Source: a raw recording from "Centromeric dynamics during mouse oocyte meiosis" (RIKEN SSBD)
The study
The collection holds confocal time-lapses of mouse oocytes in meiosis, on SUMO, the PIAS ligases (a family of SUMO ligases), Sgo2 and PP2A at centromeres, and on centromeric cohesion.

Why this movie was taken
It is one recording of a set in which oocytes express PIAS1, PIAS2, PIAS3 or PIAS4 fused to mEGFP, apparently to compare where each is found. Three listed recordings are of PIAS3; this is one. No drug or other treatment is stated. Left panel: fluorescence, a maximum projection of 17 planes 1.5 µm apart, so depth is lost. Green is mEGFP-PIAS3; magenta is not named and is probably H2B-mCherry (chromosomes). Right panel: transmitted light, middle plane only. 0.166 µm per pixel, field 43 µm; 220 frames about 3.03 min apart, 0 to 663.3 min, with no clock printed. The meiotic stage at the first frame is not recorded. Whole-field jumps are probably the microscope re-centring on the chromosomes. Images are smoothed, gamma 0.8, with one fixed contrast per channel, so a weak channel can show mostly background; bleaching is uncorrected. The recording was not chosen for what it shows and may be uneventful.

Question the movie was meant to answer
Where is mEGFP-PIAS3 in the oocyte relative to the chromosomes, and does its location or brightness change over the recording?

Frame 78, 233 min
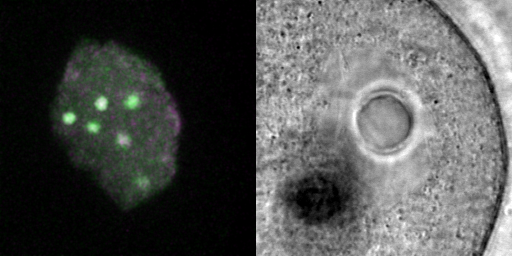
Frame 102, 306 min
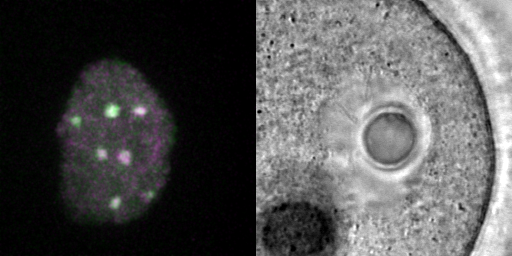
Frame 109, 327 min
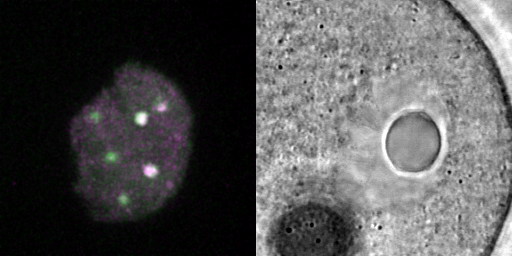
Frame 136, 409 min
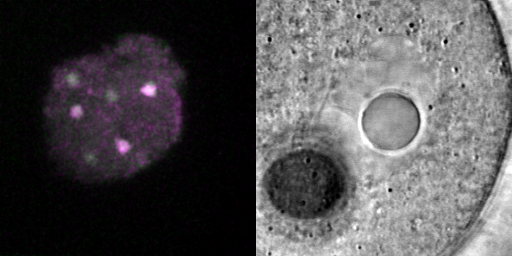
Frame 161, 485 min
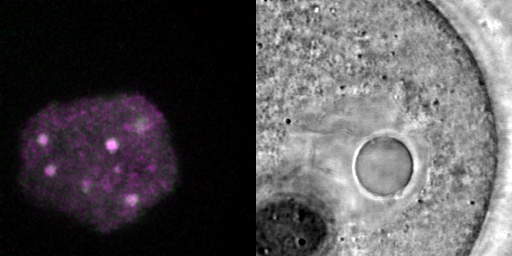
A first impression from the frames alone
Bodies at the nucleolus look H2B-rich and PIAS3-poor while free bodies stay PIAS3-rich, suggesting two classes. Seen: in the sampled frames at 264, 303, 321, 327, 339 and 409 min, the bodies beside the nucleolar outline carry the strongest presumed H2B. Those farther away, toward the cell interior, are mostly PIAS3-dominated. The notes dropped a classification because one body's ratio flickered, but the association with position recurs over more than two hours. Inference: perinucleolar heterochromatin may recruit less PIAS3 than other chromocentres, may exchange it faster, or the PIAS3-rich bodies may be partly non-chromatin assemblies. Depth, a maximum projection taken separately per channel, and bleaching could bias the ratios. By about 660 min H2B dominates nearly everywhere, so the distinction is clear only in a middle window.

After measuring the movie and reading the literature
Nucleolus-side chromatin spots look richer in histone
In one mouse oocyte that never resumed meiosis, two of three chromatin spots beside the nucleolus showed more histone signal relative to the SUMO ligase PIAS3 than three spots elsewhere, but the ligase is not scarce there and two separate classes of spot are not supported.

What is missing comes first. The claim needs distance to the nucleolus in 3D, each body's own plane and a chromatin marker; the projections allow none. Three tests that could be run went against it: a two-class fit, a within-body test and replication.

This oocyte keeps its germinal vesicle for all 663 min, while the two other PIAS3 oocytes break down within about an hour. Its four to eight compact bodies carry mEGFP-PIAS3 and presumed H2B. They look like chromocentres; that is inference.

The spatial impression is in the pixels. In frames 78-138 red/green is about 1.4-fold higher within 1 um of the nucleolar outline than beyond 3 um, with a negative distance relation in 77% of 61 frames. It survives other backgrounds, good registration, a flat ring control and exclusion of clipped bodies. Counted by body it is thin: 2 of 3 nucleolar bodies are higher in frames 109-138 (p 0.05), and only 1 of 3 clearly in 109-150 (p 0.10).

The reading must be narrowed. Nucleolar bodies are not PIAS3-poor: green is 118 against 82, or 93 against 82 unclipped, while red is about twice as high. At equal green they have 0.49 log2 more red, but at equal red only about 7% less green. One Gaussian fits the ratios better than two, so two classes are not supported. Nor is the relation limited to a middle window: unclipped rho is -0.32 in frames 1-77, -0.28 in the window and -0.19 later, vanishing in 181-220. Position across the image also predicts the ratio.

Does place set the ratio? An apparent docking change was an identity swap. Strict tracklets show no relation within bodies, only between them, and few moved far. The cause is untested. Brighter chromocentres with non-proportional PIAS3 are the simplest account; chance in six bodies is close behind.

Could projection have produced it? Partly: single bodies flicker 3-7 times above pixel noise, plausibly from coarse z sampling with a separate maximum per channel, and a depth bias cannot be excluded.

L4 and L5 give no usable replicate; a clipped PIAS4 movie shows the same sign, which argues against anything specific to PIAS3.

The source paper was not found. The nearest paper opened, PMC10716162, already shows H2B-rich mobile chromocentres associating with the nucleolus; PMC9194678 shows SUMO at pericentromeric heterochromatin. What is left as new is one ratio in one cell.

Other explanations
1. Chance arrangement of about six bodies in one cell. For: p 0.05-0.10, one ordinary nucleolar body, relation lost late. Against: same sign in frames 1-77, but these are the same cell and partly the same bodies. 0.25.
2. Projection or optics. For: 1.5 um z steps, a maximum taken separately per channel, possible axial chromatic offset or depth attenuation, flicker 3-7 times pixel noise, and an x-position effect. Against: averaged over 61 frames the sign holds, ring ratio flat, lateral registration good; bodies at the rim (0.33) and inside the outline (0.42) agree. A systematic depth bias is untested. 0.15.
3. Nucleolar position lowers PIAS3 recruitment or speeds exchange. For: R/G higher at equal G. Against: absolute G not lower, shortfall at equal R about 7%, no within-body change with distance. Exchange was not measured. 0.07.
4. Free bodies are non-chromatin assemblies. Against: they also show red above background. 0.03.

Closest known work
Nearest: PMC10716162 (opened at passages), live mouse oocytes with a major-satellite probe and H2B-RFP. Same: H2B-enriched chromocentres of varied volume, spread out in NSN nuclei, mostly nucleolus-associated and mobile in SN nuclei. Differs: no PIAS3 and no ligase/H2B ratio against nucleolar position in the passages read. Left as new: only that ratio, in one cell.
PMC9194678 (opened at passages): SUMO at pericentromeric heterochromatin in maturing and NSN oocytes. Differs: no PIAS3 and no nucleolar versus free comparison in the passages read.
PMC9527251 (opened at passages): NSN-to-SN transition ex vivo with H2B-YFP time-lapse. Differs: no PIAS.
PMC4016838 (not opened; abstract): time-lapse of SN and NSN chromatin.

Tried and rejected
Track 0 first seemed to become H2B-rich on docking (within-track rho -0.45); the montage shows an identity swap at frames 71-72 (suspected also near 60-61), so it was dropped. Strict linking: no within-body relation. Of tracklets that approached the nucleolus, 224 rose, 208 did not; 49 shifted ratio with little net movement. Track 17 rose late but its links are gappy. Pooled p of 1e-15 rejected as pseudoreplication; the bootstrap CI in a check likewise ignores body identity. Perinucleolar background red rejected: ring flat. Clipping rejected as the sole cause: the effect survives excluding clipped bodies.

